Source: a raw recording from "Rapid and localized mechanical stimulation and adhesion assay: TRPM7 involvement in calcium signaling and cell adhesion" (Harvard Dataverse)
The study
The authors vibrate the gel beside human umbilical vein endothelial cells (HUVECs) with a glass probe and measure intracellular calcium. One series varies the gel coating, to vary adhesion; another compares TRPM7 siRNA with non-targeting siRNA.

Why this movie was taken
It is one of many recordings in the coating series, collected to compare calcium between conditions. NORMAL is read as the control: 20 kPa polyacrylamide gel, crosslinker-activated and fully fibronectin-coated, no siRNA; 37 °C. Left: DIC. Right: same field, YPet/ECFP ratio of the Cameleon sensor (higher = more calcium), log scale: blue ≤1.5, cyan 2.0, green 2.7, yellow 3.7, red ≥5. Brightness follows sensor fluorescence; colour in dim areas is unreliable. 40x widefield; pixel size about 0.4 µm (inferred). The 14 frames are uneven: 0, 30, 60, 90, 120, 242, 247, 251, 261, 271, 281, 291, 321, 351 s. One stimulus falls in the unfilmed gap between frames 5 and 6: a probe set 6 µm from the cell edge, vibrated briefly at about 207 Hz, then lifted. Its position is not logged. No bleach or drift correction.

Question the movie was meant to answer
Does the calcium ratio in this cell differ before and after the vibration, and if so where and for how long?

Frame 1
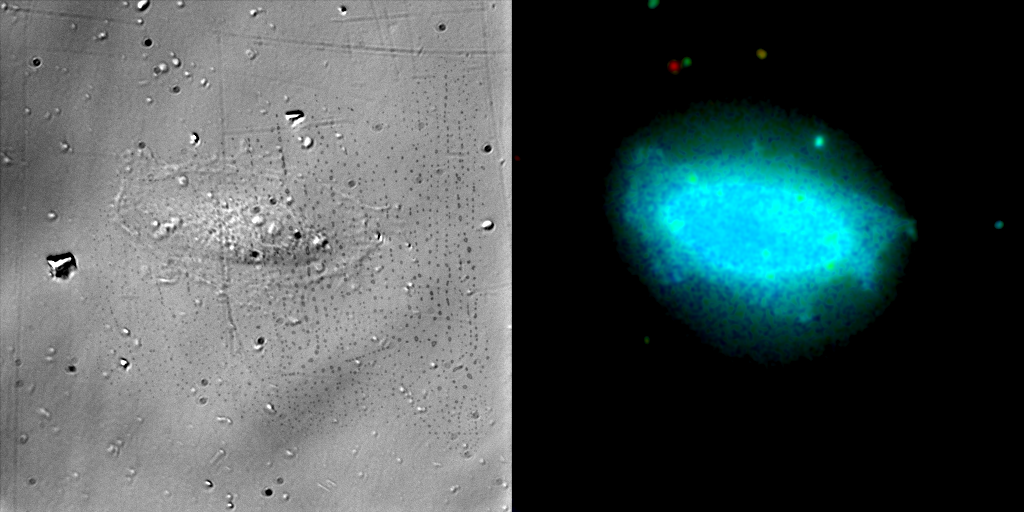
This is a single endothelial cell from a human umbilical vein, spread on a fibronectin-coated gel with no neighbour touching it in this field, so any response should arise within the cell itself. Its integrins bind the fibronectin and link through focal adhesions to actin, giving gel movement a route into the cell. In endothelial cells generally, pumps hold cytosolic calcium near 100 nM, about ten-thousandfold below the medium, and load the ER. Opening membrane channels (TRPM7 is this study's candidate) or ER release channels can therefore raise calcium within seconds. Cameleon reports this: calcium-bound calmodulin folds the sensor, increasing energy transfer from ECFP to YPet. The experiment asks whether brief gel vibration triggers such a rise.

For now the cell appears to be at rest. The ratio is nearly even at about 2 across the thick, granular cell body, with no wave or local hotspot at an edge. It is slightly lower in the middle, perhaps over the nucleus. The few high-ratio dots are probably sensor aggregates or autofluorescent vesicles, since similar dots lie off the cell. The thin margin holds little sensor, and out-of-focus light extends its apparent edge, so calcium there cannot be judged. One frame cannot establish that this baseline is steady.

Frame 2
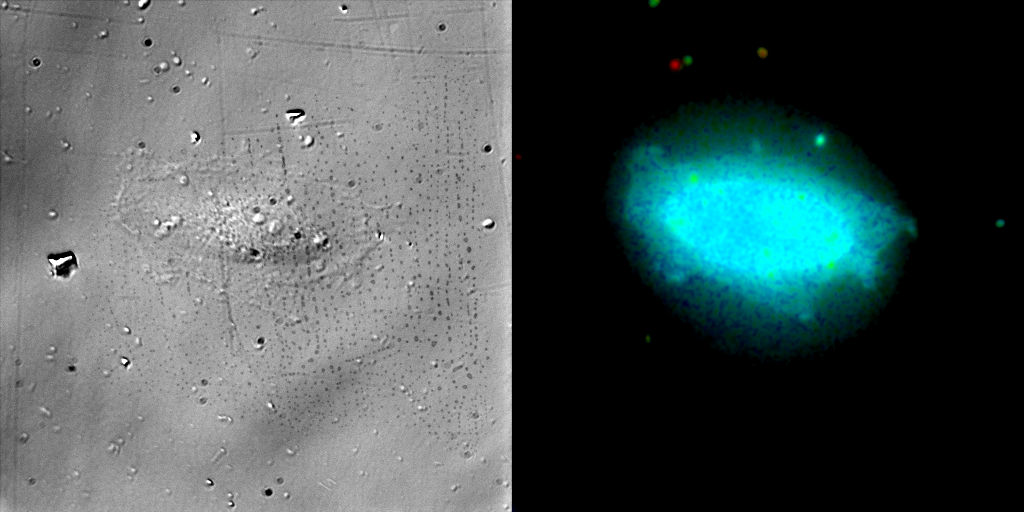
The cell still appears to be at rest, as expected before any vibration. Its Cameleon ratio has edged up slightly, from just under 2 to about 2, but the shift is nearly uniform across the cell body. No part of the margin leads and no wave crosses the cell. The slightly lower central patch, perhaps the nucleus, remains and has shifted along with its surroundings. Calcium entering through membrane channels or released from the ER at one site would usually produce a local gradient first, although 30 s between frames could miss a brief one.

A small drift in resting calcium is possible, but a measurement drift is at least as likely, because some particles off the cell also shift toward higher ratios and they cannot be reporting this cell's calcium. The cell outline in DIC is unchanged, with no sign of contraction or retraction. The resting baseline is therefore close to steady but not perfectly flat, so a later change this small should not be credited to the vibration.

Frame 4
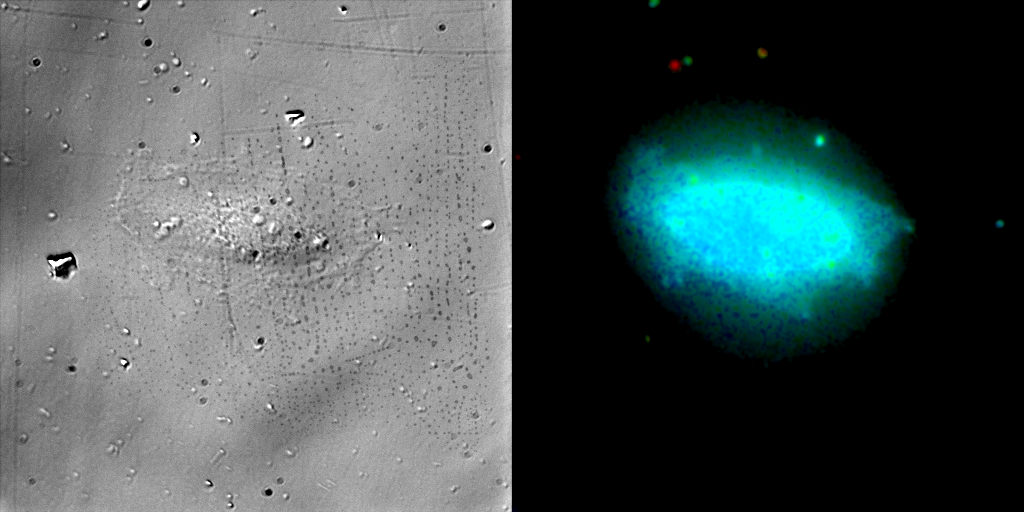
The endothelial cell still shows no convincing calcium event before the vibration. The slight Cameleon rise noted earlier has not continued: the ratio stays close to 2, easing a little across the middle and on one flank of the cell body while the opposite flank holds. That reversal makes the earlier rise look like baseline wander rather than the start of a response.

The new side-to-side tilt could mean slightly lower calcium on one flank, where pumps might be clearing it faster. However, free calcium usually evens out across a cell within tens of seconds unless local entry or removal sustains a difference. A small misalignment of the ECFP and YPet images is more likely, because the thin margins tilt the same way and an isolated bright particle also looks lopsided in ratio.

The cell stays attached, but it is not perfectly still: one pointed tip and the thin margin beside it have crept inward by roughly 1–2 µm since the start. This slow withdrawal happens at resting calcium, so it is probably ordinary edge turnover. After the vibration, neither a similarly weak gradient nor a similarly slow edge movement should count as a response.

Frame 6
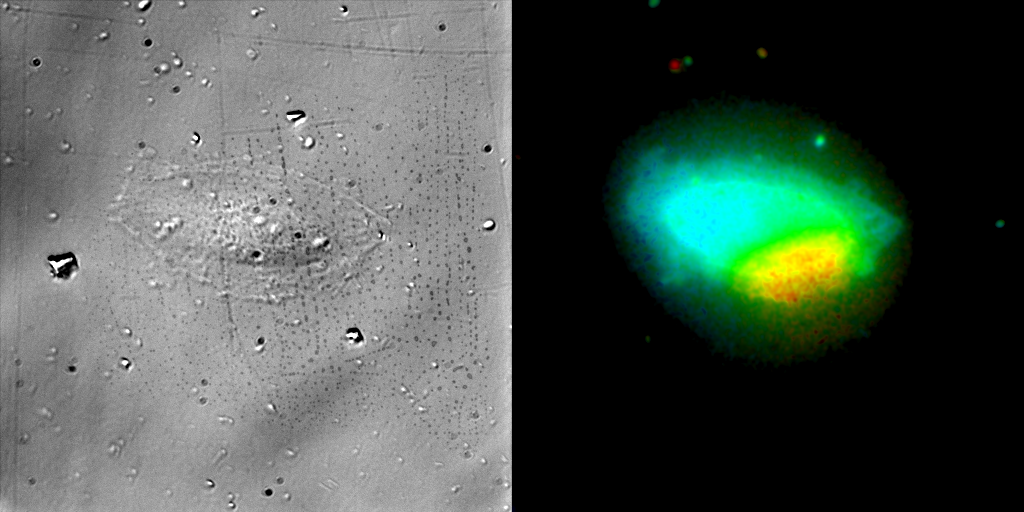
The endothelial cell now has a strong, local calcium rise on the flank of its body nearest one stretch of margin. This is the first frame after the vibration, about 242 s in the acquisition schedule rather than 135 s. The Cameleon ratio there has jumped from about 2 to nearly 4; it falls to about 2.5 within some 12 µm and stays near 2 at the far end. Off-cell particles barely change, so drift or misalignment cannot explain it.

With buffered calcium diffusing at about 40 µm²/s in cytosolic extract [PMC9941478], so steep a boundary should blur within a few seconds unless calcium is still entering or being released. The frame therefore probably catches an early wave or a sustained local source: mechanically opened membrane channels, perhaps amplified by ER release, or a small membrane tear.

The margin on this flank has also retracted. A small lobe has pulled in by about 9 µm since 120 s, the edge beside it and the nearest cell tip by about 4 µm, much faster than their earlier creep, while the opposite tip holds. Myosin contraction or adhesions loosened by the shaking could do this. A new object on the gel, 20–25 µm beyond this flank, may mark the probe, though it resembles older debris. The vibration was unfilmed, so onset time and the order of retraction and calcium rise are unknown.

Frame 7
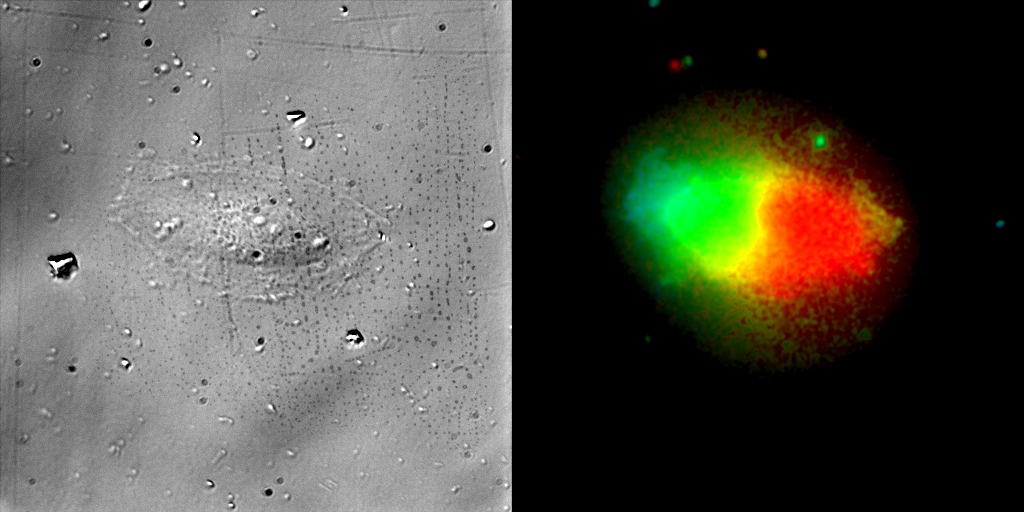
Calcium is now spreading through the endothelial cell as a wave, while more is still being added behind the front. In the 5 s since the last frame (now about 247 s on the schedule), the Cameleon ratio in the starting flank has climbed from about 4 to 4.8, with patches at the top of the scale. The high region has swept roughly 25–35 µm, at 5–7 µm/s, to the opposite flank and fills the nearer half of the body. The far half has risen too, from about 2.2 to 3.0, least at its tip (2.4). Off-cell particles stay nearly constant.

Diffusion from a finished pulse would have diluted the source, so this weakens that explanation. Continued entry through membrane channels, calcium-triggered release from ER IP3 receptors, or both probably sustain it; a small membrane tear remains possible. In an earlier version of this assay, spread to the far side of HUVECs needed both calcium influx and PLC-dependent ER release [PMC3203865]. The steep mid-cell boundary may be the front itself.

The margin on the starting flank is still pulling in, about 1 µm in these 5 s, so it retracts while calcium is highest. The cell remains attached.

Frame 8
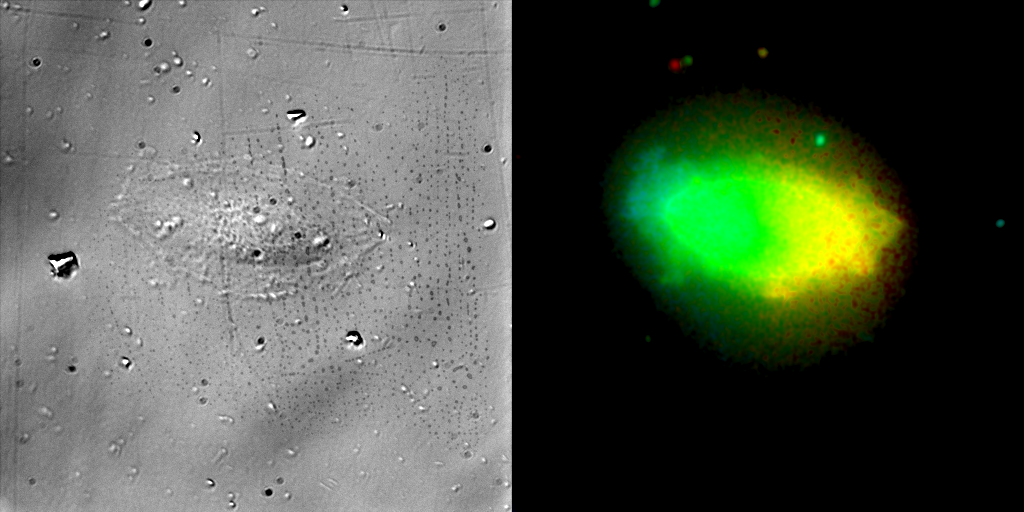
The endothelial cell is now removing calcium faster than it gains it. In about 4 s (now roughly 251 s on the schedule), the Cameleon ratio in the starting half has fallen from about 4.6 to 3.5, still highest toward that end. The far half has eased from about 3.0 to 2.6 and become more even, its tip holding near 2.4, and off-cell particles change much less.

Spreading alone should have raised the far half as the source fell, so net removal is likely, probably by plasma-membrane pumps, SERCA refilling the ER and mitochondrial uptake. Input must also have weakened, perhaps through channel closure or inactivation of IP3 receptors. This argues against a large tear that stayed open, though a small one that resealed would fit.

The mid-cell boundary has softened without advancing, so my earlier reading of it as a travelling front looks less likely: the whole cell responded, but the strongest rise stayed in one half. The lobe and margin on the starting flank remain withdrawn, and the inward movement continues slightly as calcium falls. The rest of the cell stays spread and attached.

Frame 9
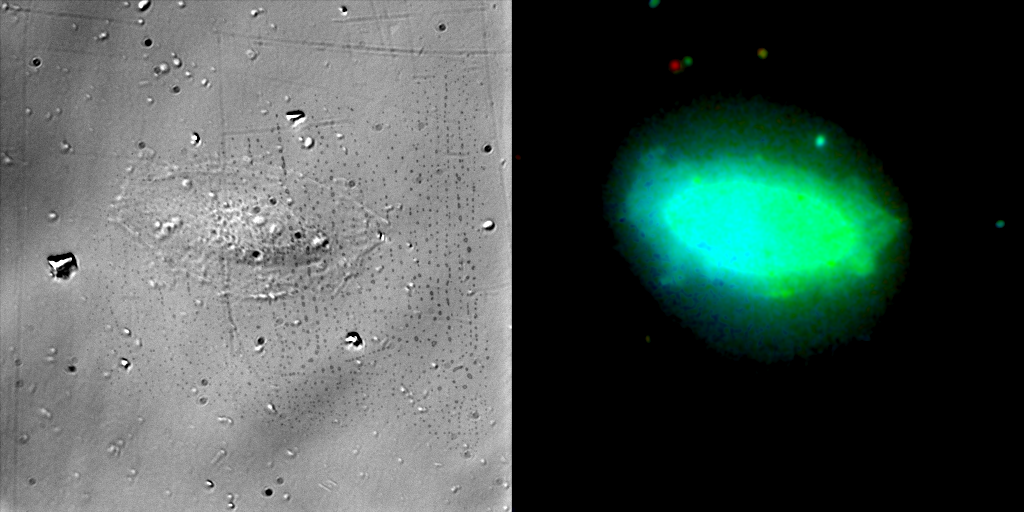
The endothelial cell has removed most of its calcium load and is close to rest again. Over about 10 s (now roughly 261 s on the schedule), the Cameleon ratio in the starting half has dropped from about 3.5 to 2.3, and in the far half from 2.6 to 2.1. The bright particle beside the body and those off the cell change far less, so this is a real recovery.

Both halves lost about four-fifths of their remaining excess over the resting ratio, and the steep mid-cell boundary has almost gone, so removal of similar relative speed throughout the cell again outweighs spreading. Plasma-membrane pumps and SERCA are probably doing most of it. Such fast recovery implies that the source has largely shut off, which further weakens the idea of an unsealed tear but does not separate channel entry from ER release.

The starting end remains higher by about 0.2–0.3. That is several times the end-to-end difference seen at rest, so it is probably residual calcium rather than image misalignment. The strong rise lasted about 20 s on film, plus any unseen onset. The cell stays attached, with the margin on its starting flank still withdrawn.

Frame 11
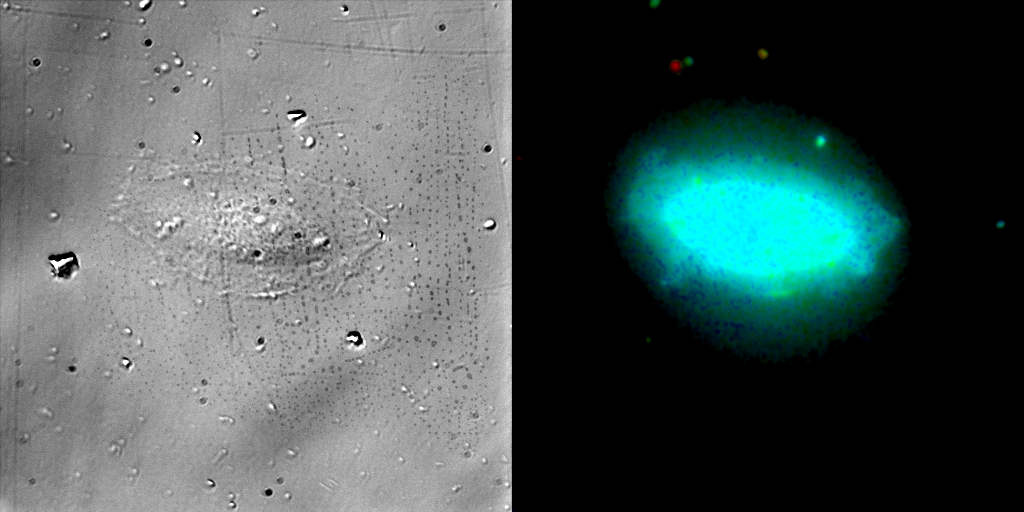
The endothelial cell has returned almost to resting calcium, so entry and release are again nearly balanced by removal. Most of the remaining fall came in the first 10 s, by about 271 s on the schedule, when the Cameleon ratio averaged about 2.05. At 281 s it is nearly even at about 2.04. The middle of the body is lowest at 271 s, as it was before the vibration, but it does not drop below its resting value, so there is no undershoot.

The starting end no longer stands out, as expected once residual calcium has been cleared. In many cells, emptied ER stores trigger store-operated entry that holds a plateau. Here the ratio is only 2–3% above its pre-vibration level; that could be the last of the recovery or a very small plateau, but it is close to measurement drift. Any such entry is therefore probably small or matched by pumps, and a large persistent leak is unlikely. The filmed response lasted about 30 s. The cell remains attached, and its withdrawn margin has not returned.

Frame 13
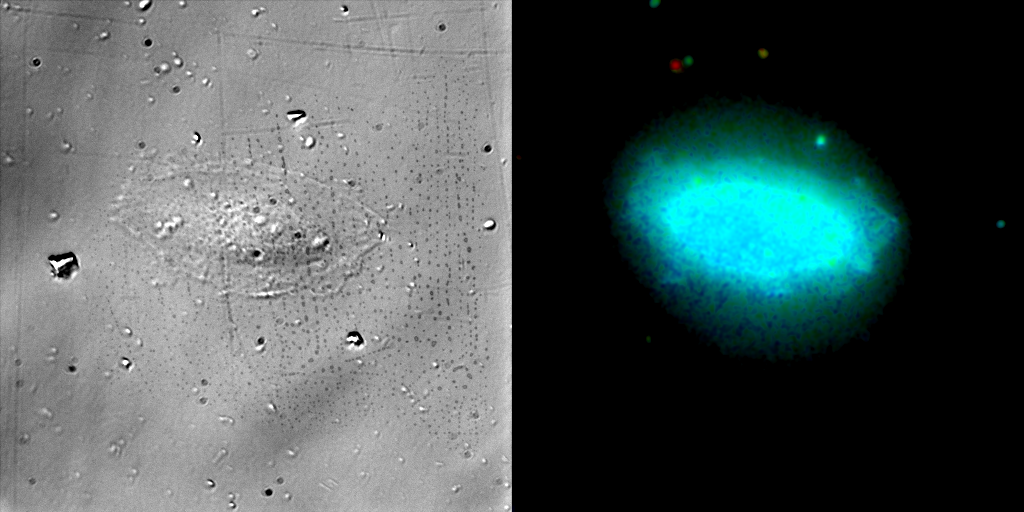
The endothelial cell stays at rest, with pumping still balancing calcium entry and release about 40 s after the last frame (now about 321 s on the schedule). The Cameleon ratio has eased to about 2.01. It is marginally lower in the middle of the body, as in the first frames, perhaps over the nucleus, and no lower there than before the vibration, so there is no undershoot.

The weak flank-to-flank tilt is probably image misalignment: the isolated particle beside the body is lopsided too, and its lopsidedness has reversed since 281 s.

Endothelial cells stimulated with agonists such as histamine often fire repeated calcium spikes. None is filmed here, which fits one brief input without continuing IP3 production. However, a spike as short as the first could fit inside the last 30 s gap.

The cell edge is remodelling on the flank where calcium rose. The lobe that pulled in stays withdrawn, with its inward movement now very slow, but between it and the cell tip a new, thin, curved edge has appeared since 291 s. The cell has probably extended a thin lamella there, as endothelial edges also do spontaneously; nothing here ties it to the calcium transient.

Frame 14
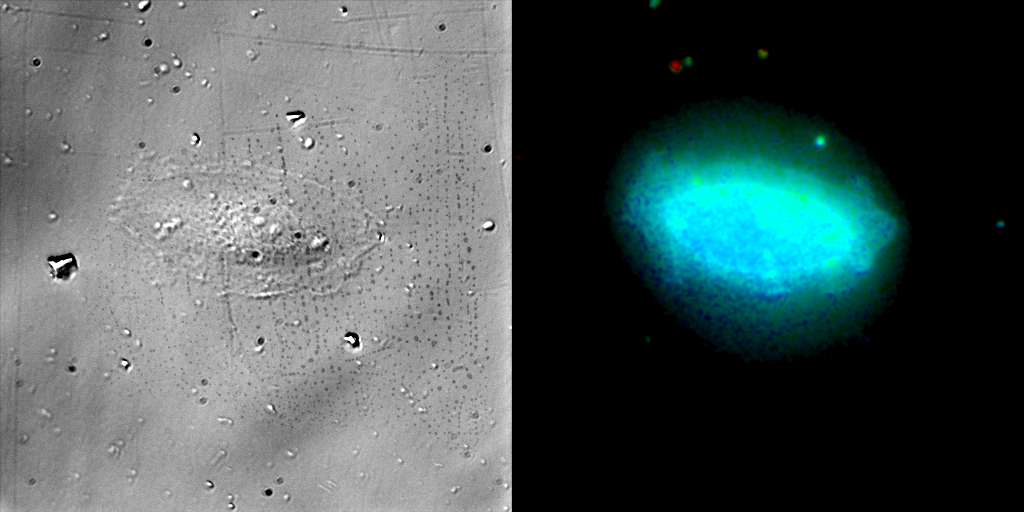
The endothelial cell is still at rest in this final frame, 30 s later, with pumping matching calcium entry and release. Its Cameleon ratio has slipped just below 2 in the middle and along one flank. This is probably measurement drift, perhaps bleaching, plus misalignment: two off-cell particles also shift slightly lower, and the particle beside the body keeps the same lopsidedness. A slight real fall cannot be excluded, but it is within the pre-vibration wander.

The cell therefore gave one filmed transient: a rise from about 2 to nearly 5 in one half, about 3 in the other, and recovery within about 30 s. Its return to baseline argues against lasting membrane damage. Its shape did change: the lobe and margin on the responding flank remain withdrawn, and the newer thin edge beside them persists. The timing fits a response to vibration, but the unfilmed gap and unlogged probe position leave cause and direction unproven. Without blocking channels or emptying the ER, this recording cannot separate TRPM7 or other channel entry from store release.

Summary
This isolated endothelial cell keeps resting calcium low by pumping against entry and ER release. Its fibronectin adhesions give gel movement a mechanical route to its membrane and cytoskeleton. From 0 to 120 s (schedule times) its Cameleon ratio stayed near 2, with small wander and no wave. At 242 s, the first frame after the unfilmed vibration, calcium was already high on one flank, at a ratio near 4. By 247 s the rise had swept across to the opposite flank; the nearer half of the body averaged about 4.6, peaking near 5, and the other half about 3. Entry or release was then outpaced by removal, probably by plasma-membrane pumps and SERCA: in the nearer half the ratio fell to about 3.5 at 251 s, 2.3 at 261 s and close to 2 by 271–281 s. It stayed near rest to 351 s, with no second rise filmed.

The cell also changed shape. The margin on the responding flank had pulled in by 242 s, retracted a little further while calcium was high, and stayed in. By 321 s a thin new edge had appeared beside it.

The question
Yes, calcium differs before and after the vibration, but only briefly. The five frames from 0 to 120 s give a baseline near 2. The frames at 242, 247 and 251 s show the rise, starting on one flank and strongest in one half, though even the far tip rose to about 2.4. Those at 261–281 s show recovery, so the filmed response lasted about 30 s. Later frames match baseline to within 1–2%.

The movie answers where and roughly how long clearly, but onset, true duration and cause only partly. The gap hides the start, the probe position is unlogged, and one cell without a sham trial cannot exclude a spontaneous event. Three other fully coated cells also rose in their first frame after vibration and never before it, while one low-fibronectin and one uncoated cell gave no transient; this makes coincidence unlikely. A new object on the gel lies beyond the responding flank, which fits a local stimulus without proving it.

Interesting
1. A small lobe on the responding flank retracted by about 9 µm, and the nearby edge and cell tip by about 4 µm, between 120 and 242 s. The lobe moved about 3 µm more by 261 s, then slowed; the opposite tip held. The margin and tip were already creeping in before vibration, by about 2–3 µm in 120 s. Calcium–calmodulin could have activated myosin, or the probe could have loosened adhesions. I am sure of the retraction but not its cause, and the three other fully coated cells showed no such retraction of the responding edge. Film the gap with traction beads, with and without a myosin inhibitor.

2. Calcium crossed the cell's short axis in seconds but kept a sharp boundary halfway along its long axis. Local entry, uneven ER release or the nucleus could explain this. In an earlier version of this assay, removing external calcium abolished most responses, while blocking PLC or emptying the ER left mainly local ones [PMC3203865]; spread across this cell may therefore combine entry with ER release. The boundary is clear; its mechanism is not. Image faster with nuclear and ER markers, comparing calcium-free medium with emptied ER stores.

3. Calcium recovered at a similar relative rate in both halves, losing about four-fifths of its excess ratio between 251 and 261 s, without a clear plateau. This suggests little store-operated entry or strong pumping. I am moderately confident, since the ratio stayed 2–3% high at 271–281 s, close to drift. Block SERCA, plasma-membrane pumps or Orai channels separately.

